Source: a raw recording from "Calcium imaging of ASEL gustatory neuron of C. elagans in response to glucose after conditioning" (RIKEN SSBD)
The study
Adult worms were fed overnight on NaCl-free plates with 100 mM glucose (conditioned) or without glucose (naive), then held in a microfluidic device while glucose at the nose was stepped. The groups are naive wild type (control), conditioned wild type, and conditioned unc-13(e51), a mutant defective in synaptic transmission.

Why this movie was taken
It is one of several recordings collected to compare ASEL calcium between these groups; this worm is conditioned wild type. The head is shown, with the FRET calcium indicator YC2.60 in ASEL. Left: CFP; middle: YFP (shared grey scale, gamma 0.65); right: YFP/CFP ratio, blue (1.7 or less, lower calcium) through cyan, green and yellow to red (4.9 or more, higher calcium), brightness following total fluorescence. Colour at dim edges or in autofluorescent tissue is not a calcium readout. 241 frames, 0 to about 131 s (about 0.546 s per frame), 0.4 µm per pixel. Glucose is 15 mM, then 0 mM from about frame 101 (about 55 s), then 15 mM from about frame 201 (about 109 s); switch frames are inferred from the protocol. Images are background-subtracted and smoothed; motion, focus, bleaching and bleed-through are uncorrected.

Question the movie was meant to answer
Does the YFP/CFP ratio in ASEL change when glucose is removed or returned in a glucose-conditioned wild-type worm, and if so when and in which direction?

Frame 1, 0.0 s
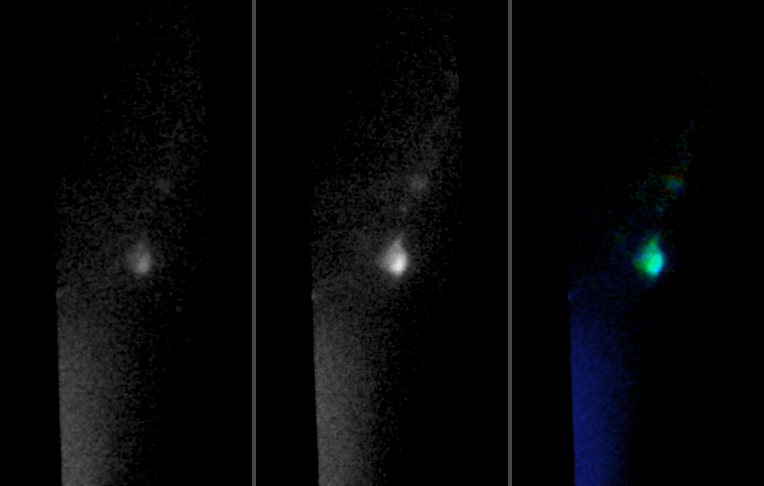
ASEL is the left member of the ASE pair of taste neurons: its soma sits in the head, a dendrite runs to a ciliated ending exposed at the nose, and an axon synapses in the nerve ring. For salt, other work shows that ASEL is excited by rising NaCl, through receptor guanylyl cyclases, cGMP and TAX-2/TAX-4 channels, with voltage-gated calcium channels carrying the signal onward. How glucose reaches this pathway, directly at the cilium or through other neurons, is less clear. The unc-13 group tests whether synaptic transmission contributes.

This worm spent the night on glucose without NaCl, so the experiment asks whether ASEL in a conditioned animal reacts to glucose removal, to its return, or to neither. In YC2.60, calcium binding to calmodulin draws CFP and YFP together, so the YFP/CFP ratio rises with calcium.

ASEL is now in 15 mM glucose, and its soma, tapering toward the nose into what is probably the base of the dendrite, has a lower-middle ratio, roughly 2.5 to 3.3. This suggests moderate calcium rather than strong activation, although one frame cannot establish a stable baseline. The dim process is too noisy to read, and the broad low-ratio tissue behind is probably autofluorescent gut.

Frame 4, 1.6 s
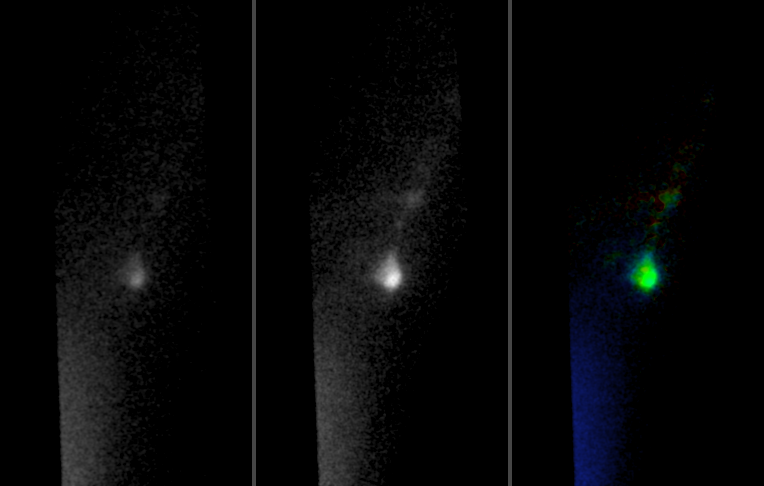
ASEL's calcium has probably begun to rise with no glucose step to cause it, since the worm is still in 15 mM glucose, more than 50 s before removal. The soma's ratio stays mostly around 2.5 to 3 for the first second, then reaches about 3.3 across most of the cell body at 1.6 s. CFP dims while YFP holds or brightens slightly, the reciprocal change expected when calcium-bound calmodulin increases FRET in YC2.60, and not what simple bleaching or defocus would give.

The head also shifts tailward in the same last step, so part of the rise could come from movement changing the overlap between channels or the autofluorescent background. If the rise is real, it may reflect spontaneous activity, input linked to head movement, or a reaction to the start of illumination; nothing here separates these. Because it appears in only one frame, it shows mainly that the baseline is not steady, which any later glucose response must exceed.

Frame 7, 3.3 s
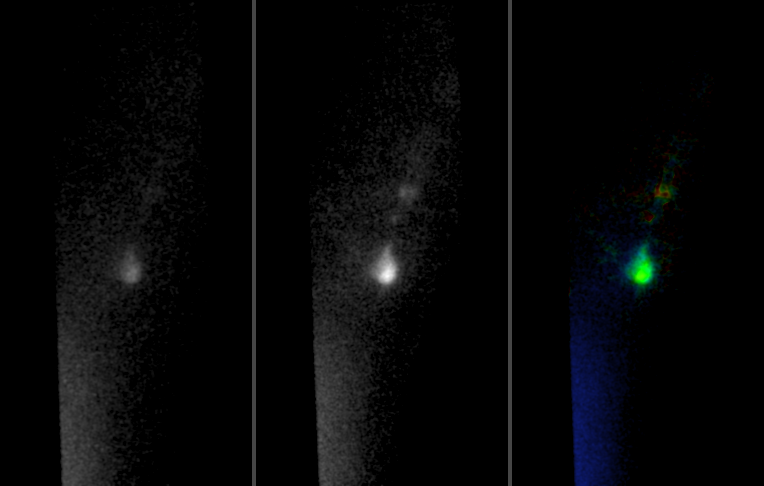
ASEL holds its raised calcium for the rest of these seconds, still in constant 15 mM glucose. The whole soma averages about 3.3 to 3.4 from 2.2 to 3.3 s against 2.7 to 2.8 in the first second, with CFP about a tenth dimmer and YFP slightly brighter. The rise has therefore lasted several frames and is not a single-frame flicker. A brief bout of calcium entry, then balanced by pumping and buffering, would fit; because it began as the head moved and soon after recording started, its trigger could be movement-related input, the light, or spontaneous activity.

Brief patches near 4 do not look like local calcium signals: they sit at the noseward end at 2.2 s, jump to one flank by 2.7 s and are gone at 3.3 s, as the head slides back noseward. Imperfect CFP–YFP overlap and noise explain them better, so the average over the soma is the safer measure.

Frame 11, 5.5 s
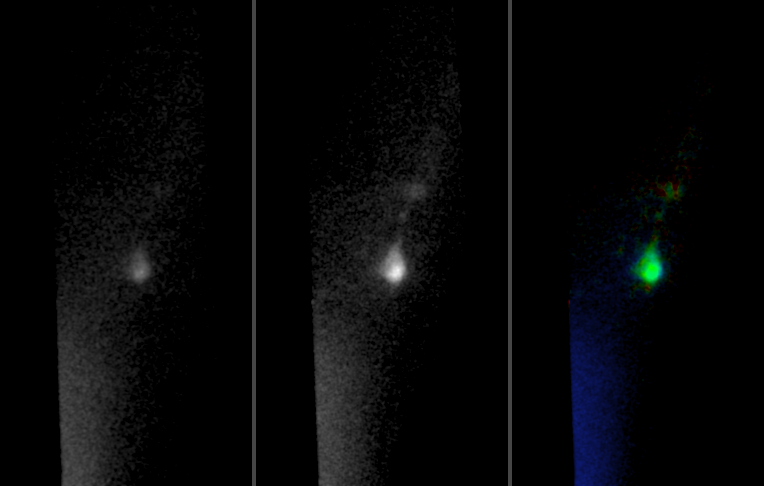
ASEL eases slightly but stays activated above its starting level, still in constant 15 mM glucose. The soma's ratio dips to about 3.1 at 3.8 s, recovers to 3.3 at 4.4 s and settles near 3.1 by 5.5 s, compared with 2.7 to 2.8 in the first second. The frame-to-frame scatter here is only about 0.1, so the rise at 1.6 s stands clear of it. CFP also stays dimmer than at the start, as expected if more YC2.60 remains calcium-bound. ASEL probably keeps a slightly higher calcium entry, matched by extrusion, with no glucose step to explain it.

A small patch of high ratio where the soma narrows toward the dendrite appears only at 4.4 s and is probably noise. One flank of the soma reads higher than the other throughout, which fits a small fixed offset between the two channels better than local calcium entry. A convincing glucose response should move the whole soma beyond this range and persist for several frames.

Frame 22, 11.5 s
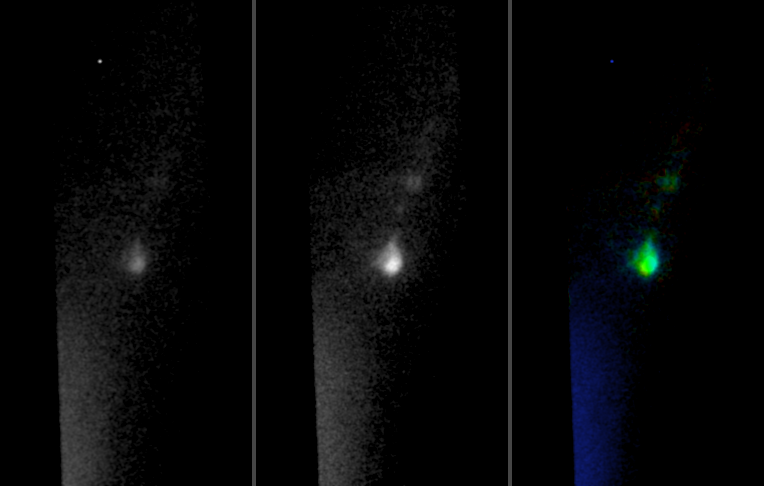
ASEL still holds its mildly raised calcium in steady 15 mM glucose, with no sustained rise or fall over these 6 s. The soma stays near 3.1 to 3.2, above the 2.7 to 2.8 of the first second, and neither CFP nor YFP shows a lasting reciprocal shift. Calcium entry and extrusion are therefore balanced at a level somewhat above where the recording began. In salt experiments, ASEL responds mainly to concentration increases and loses sensitivity after minutes of exposure (PMC8429449). A level signal would fit a neuron adapted to constant glucose, but also one that does not sense glucose, and only the coming steps can help separate these.

The high-ratio patch where the soma narrows toward the dendrite returns at 7.6 s and is gone by 8.7 s. At 11.5 s opposite flanks of the soma read roughly 3.4 against 2.7. The same flank has read higher since the start, so such a split across a cell only several micrometres wide is more likely a fixed channel offset than a calcium gradient.

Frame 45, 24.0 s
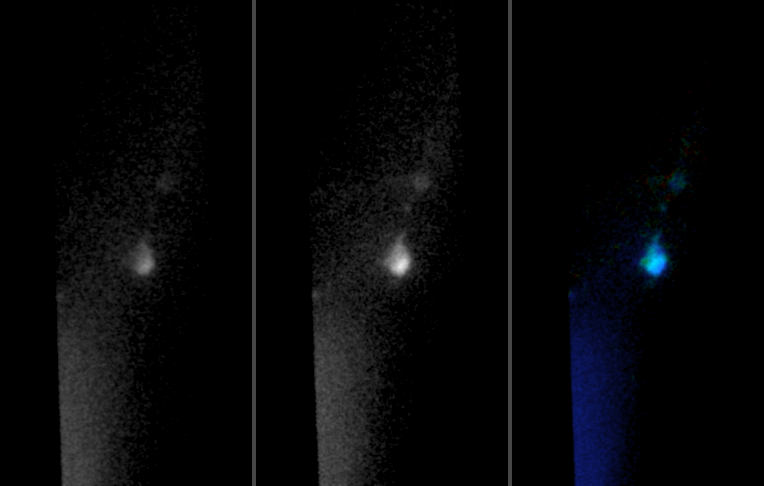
ASEL's calcium is now falling, although glucose is still constant at 15 mM and removal is about 30 s away. The soma holds near 3.1 to 12.6 s, then drops to about 2.5 by 17.5 s and more slowly to about 2.3 by 24.0 s, below even the 2.7 to 2.8 at the start. The change far exceeds the flicker. YFP dims by about a tenth while CFP brightens by about a quarter, as expected when calmodulin in YC2.60 releases calcium. Acceptor bleaching could mimic this, but the level signal from 5 to 12 s makes it unlikely to be the whole cause.

Reduced calcium entry, with pumps clearing the remainder, would explain a fast fall that slows. The neuron may be relaxing from mild activation by loading or the start of illumination, or fluctuating spontaneously or through synaptic input. The removal response must be judged against the level just before that step.

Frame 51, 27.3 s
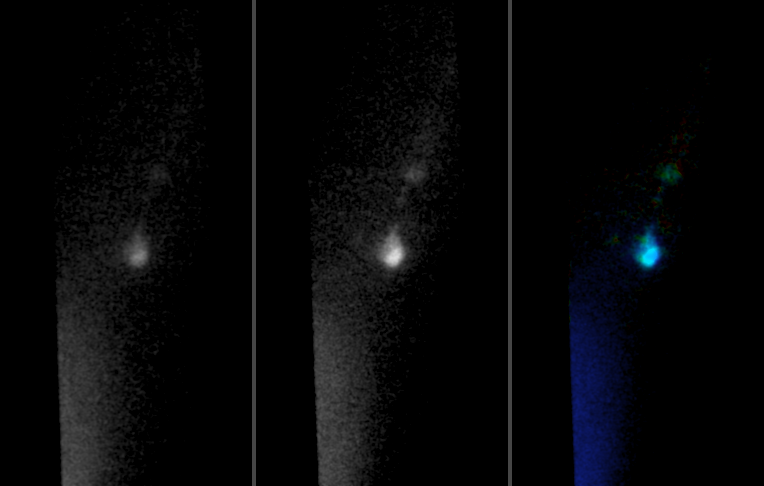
ASEL's calcium has stopped falling and now sits at a lower level, still in constant 15 mM glucose, with removal about 27 s away. The soma's ratio stays near 2.3 to 2.4. It is slightly higher at 25.1 s, lower again at 25.7 s, then near 2.4 to 27.3 s, an upward drift too small to separate from the flicker. The earlier level above 3 has not returned. Calcium entry and extrusion are probably close to balance again, with less entry than before. The levelling also weakens simple acceptor bleaching as the cause of the earlier drop, since bleaching should have continued under the same illumination.

The head shifts slightly noseward and sideways in the last second, so the final small increase may come partly from focus. The dim spot about 30 µm noseward of the soma also reads higher at 27.3 s. It is probably where ASEL's axon runs through the nerve ring, since amphid somata lie just behind the ring (PMC6748829), but one frame of it is too faint to report a calcium signal.

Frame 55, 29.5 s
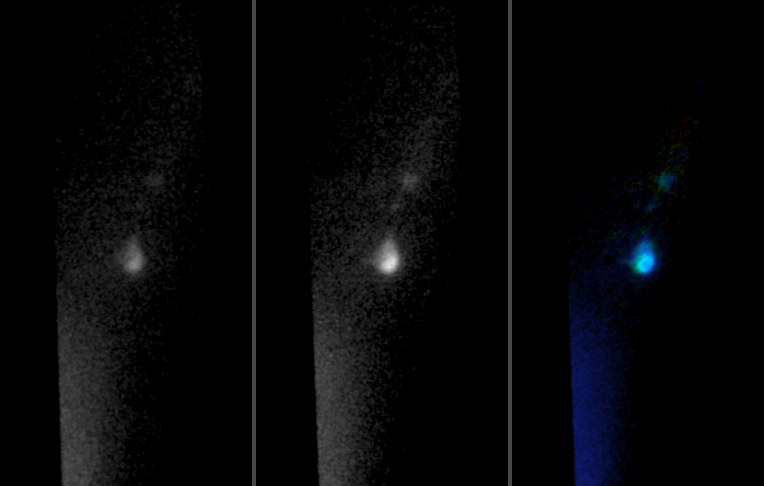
ASEL stays at its lower calcium level in constant 15 mM glucose, with no sustained change over these two seconds. The soma dips slightly to about 2.2 at 27.8 to 28.4 s and is back near 2.3 by 29.5 s. The small upward drift that ended at 27.3 s therefore did not continue and was probably flicker. Calcium entry and extrusion appear to remain roughly balanced, and the neuron has now held this level for at least 5 s after its earlier fall, though that is still too short to call it a settled, adapted state.

One flank of the soma reads higher than its centre, as it has throughout, which fits a fixed channel offset better than local calcium entry. The dim spot toward the nose also loses its higher ratio while the soma barely changes, which supports treating single frames of it as unreadable.

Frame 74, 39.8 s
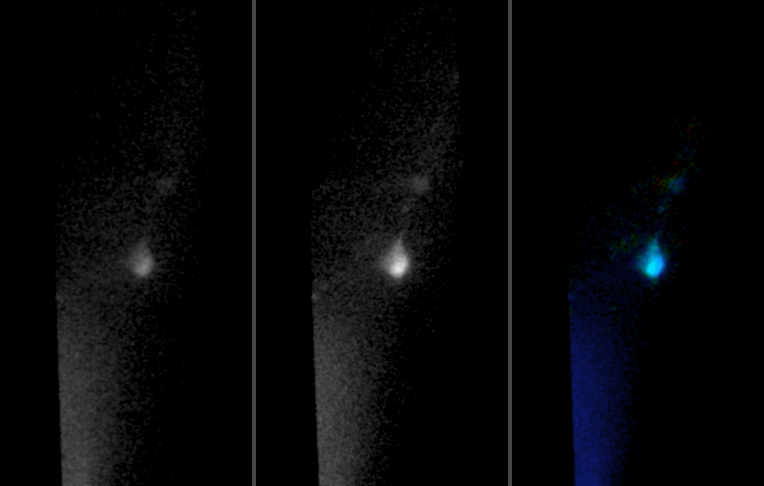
ASEL's calcium rises slightly and then begins to relax, still in constant 15 mM glucose and about 15 s before removal. The soma dips to about 2.1 at 32.8 s, climbs through 2.3 at 34.9 s to about 2.4 to 2.5 between 36.6 and 39.3 s, and is near 2.4 at 39.8 s. CFP dims and YFP brightens a little, the reciprocal change expected as calmodulin in YC2.60 binds calcium. The ratio regains less than half of its earlier fall, so irreversible acceptor bleaching does not explain all of that fall, though it could still explain part.

A brief, weak increase in calcium entry, later matched by pumping and buffering, would fit. Its source could be spontaneous depolarization or synaptic input, but not a programmed glucose step. The higher readings on one flank at 36.6 s are probably channel offset, so the centre of the soma gives the safer size. ASEL can drift by a few tenths over several seconds without a step, and a removal response must stand out from this and from the larger early drift.

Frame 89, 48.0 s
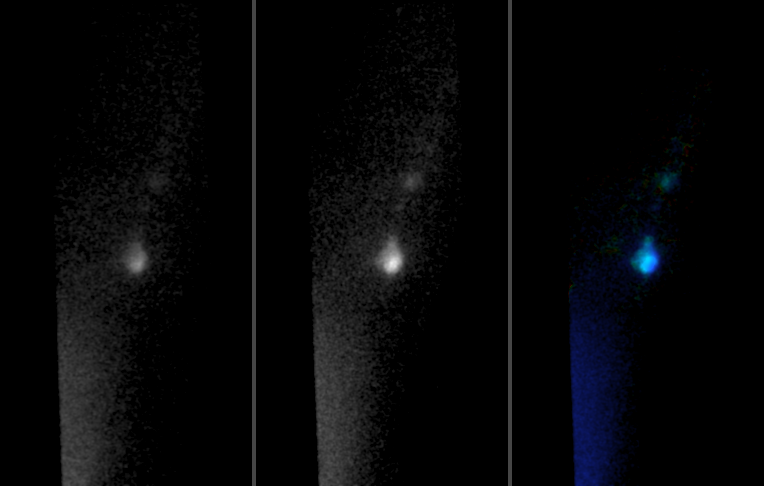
ASEL finishes relaxing from its small rise and returns to the lower calcium level it held before, still in constant 15 mM glucose and about 7 s before removal. The soma is already down to about 2.2 by 40.4 s, flickers up to 2.4 at 41.5 s, sinks to about 2.1 near 45 s and is at 2.2 at 48.0 s. Extrusion and buffering probably cleared the little extra calcium once entry fell back. Coming back to nearly the same level suggests a resting balance that the neuron drifts around, though acceptor bleaching could add a slight downward bias.

One flank still reads higher than the other, as it has throughout, so channel offset remains the likelier cause. About 2.1 to 2.4 is therefore the local reference for the coming step. A response must exceed both the recent unprompted rise to about 2.5 and the early level near 3.1 to 3.4.

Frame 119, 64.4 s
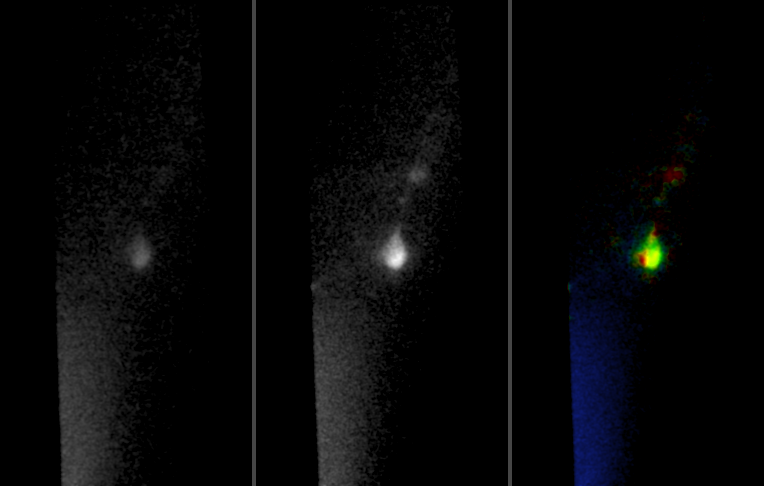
ASEL produces a strong calcium response right at the inferred glucose removal. The soma stays between 2.2 and 2.5 and is still near 2.3 at 54.6 s. It then reaches about 3.5 at 55.1 s, 4.5 at 56.2 s and the 4.9 top of the scale by 57.3 to 57.9 s, and remains above 4.5 to about 61.7 s. By 64 s it has declined to between 3.7 and 4. CFP falls by about two fifths as YFP rises by about a quarter, while the gut-like tissue keeps its ratio, so calcium binding to YC2.60 explains this better than movement or illumination. It far exceeds every earlier drift.

The spot toward the nose, probably ASEL's axon in the nerve ring, and the thin process leading to it also lose CFP and gain YFP within the same frame as the soma. Calcium therefore probably rises in the neurites too, with no delay visible at half a second per frame.

Removal probably depolarizes ASEL and opens voltage-gated calcium channels; in salt responses the L-type channel EGL-19, present in dendrite, soma and axon, regenerates such depolarization (PMC6401061). Adaptation or a pause in firing, with extrusion, then lowers the signal. Direct ciliary sensing, synaptic input, and osmotic or flow changes at the switch all remain possible.

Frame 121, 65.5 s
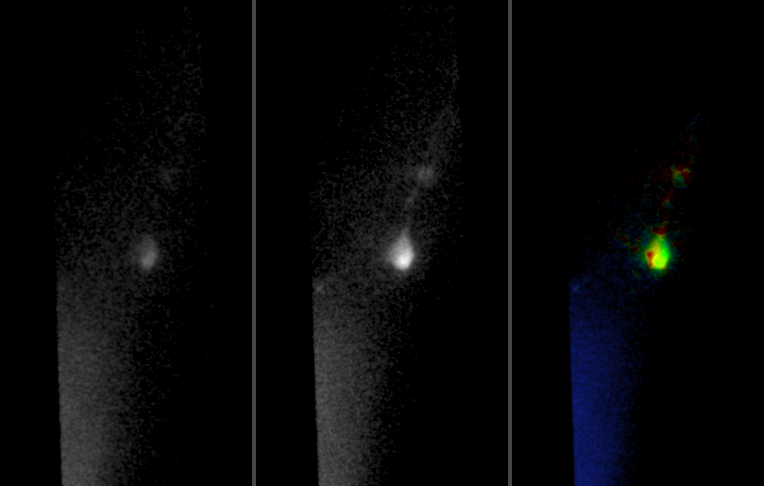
ASEL still holds much of its calcium response about 10 s after the inferred removal of glucose, and the decline has stopped. The soma flickers between about 3.7 and 4.0, dipping slightly at 65.0 s and partly recovering at 65.5 s: below the peak near 4.9, yet well above the 2.1 to 2.5 held before the switch. CFP remains dim against bright YFP, so much of the YC2.60 is still calcium-bound. Some calcium entry probably continues at 0 mM glucose, nearly matched by extrusion, although slow calcium release from the indicator could prolong the signal.

One flank stays higher in all three frames, as it was before removal, which points to a fixed channel offset and not to local entry. The base of the dendrite switches between low and high ratios within a second, too noisy to time a dendritic signal.

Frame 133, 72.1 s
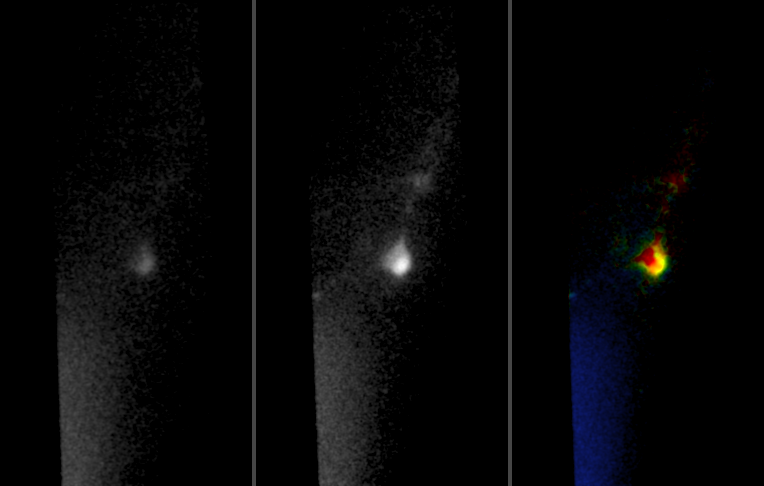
ASEL's calcium climbs again from about 11 s after the inferred glucose removal, with no new programmed step. The soma goes from about 3.9 at 65.5 s to 4.3 at 66.6 s and 4.7 at 67.1 s. It stays between 4.4 and 4.7 to about 71.5 s, its centre at times at the 4.9 top of the scale, and is near 4.4 at 72.1 s. CFP dims while YFP brightens and the gut-like tissue is unchanged, so more YC2.60 is probably calcium-bound. Simple adaptation with a steady decline does not describe the response.

Renewed calcium entry probably outpaces extrusion, perhaps through repeated depolarization during continued glucose absence or through synaptic input. ASEL can generate all-or-none depolarizations through EGL-19 (PMC6401061), so repeated bouts are plausible. Slow release from the indicator cannot produce a second rise. The spot toward the nose, probably the axon in the nerve ring, also stays high, hinting that calcium is raised in the neurites, but its CFP is too dim to size frame by frame. The flank-to-flank split at 72.1 s probably reflects channel offset.

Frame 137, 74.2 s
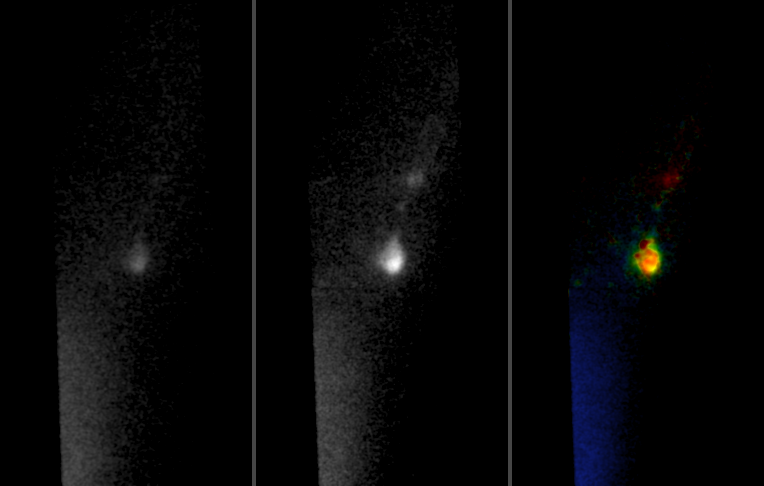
ASEL keeps its calcium high about 19 s after the inferred glucose removal, with no sustained change over these two seconds. The soma stays near 4.3 to 4.5, just below the highest level a few seconds earlier and far above the 2.1 to 2.5 before the switch. CFP stays dim against bright YFP, so much of the YC2.60 remains calcium-bound. Calcium entry probably continues and roughly balances extrusion, as would fit prolonged depolarization while glucose is absent. For comparison, ASEL stays depolarized for as long as high NaCl is applied (PMC6401061). Slow indicator release may smooth the signal but is unlikely to hold it level for this long by itself.

The flank-to-flank split narrows after 72.1 s, patches of high ratio return at 73.7 s, and the soma is more even at 74.2 s, although the same flank stays the higher one. A fixed channel offset plus noise explains this better than local calcium entry. The spot toward the nose still reads high, but with almost no CFP it cannot show how much calcium that neurite holds.

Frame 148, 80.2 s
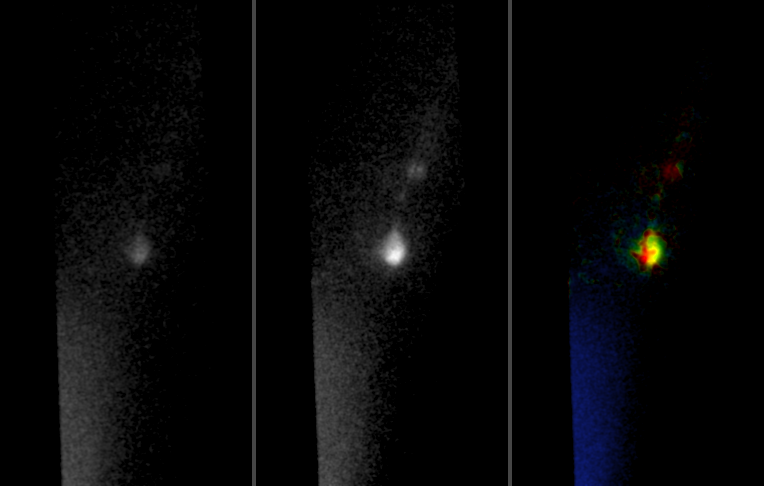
ASEL keeps its calcium high about 25 s after the inferred glucose removal, with no sustained rise or fall over these six seconds. The soma averages about 4.1 to 4.4. It is slightly lower, near 4.1 to 4.3, between 76.4 and 78.1 s, but it regains the earlier level by 80.2 s, so this is little more than flicker. CFP remains dim against bright YFP, and the soma is still far above the 2.1 to 2.5 held before the switch.

The plateau probably reflects continued calcium entry balanced by extrusion, from lasting depolarization or repeated bursts too fast to resolve here. In other work, ASEL responds mainly to NaCl increases, so prolonged activity after glucose removal may involve a different input, possibly synaptic; this worm alone cannot test that.

At 80.2 s one flank is near the top of the scale and the other near 3.9, again more likely channel offset than a calcium gradient.

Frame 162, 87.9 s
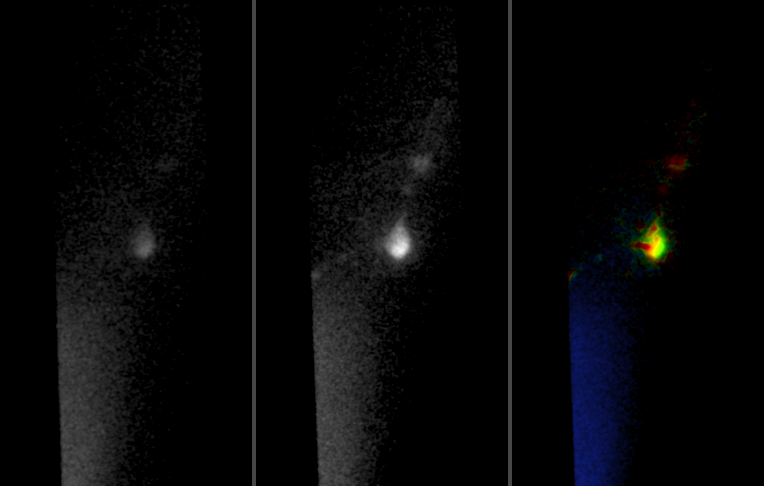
ASEL's calcium falls partway from its plateau and then rises again, about 27 to 33 s after the inferred glucose removal and with no new programmed step. The soma drops from about 4.1 at 81.9 s to roughly 3.6 by 83.0 s and to a trough near 3.0 at 85.7 to 86.2 s, still above the 2.1 to 2.5 held before removal. It starts back up at 86.8 s and reaches about 4.1 by 87.9 s. CFP brightens and YFP dims during the dip, so YC2.60 is probably releasing calcium. The fall lasts about 4 s and involves the whole soma, unlike the flicker seen earlier.

Calcium entry probably weakens, letting extrusion win for a few seconds, then resumes. That favours repeated bouts of depolarization over one steady, balanced plateau, though intrinsic excitability and synaptic input remain equally possible. The rebound is a whole-soma change with reciprocal CFP and YFP shifts, and it is faster than the fall. The spot toward the nose dips and recovers with the soma, so the neurites probably share the pause.

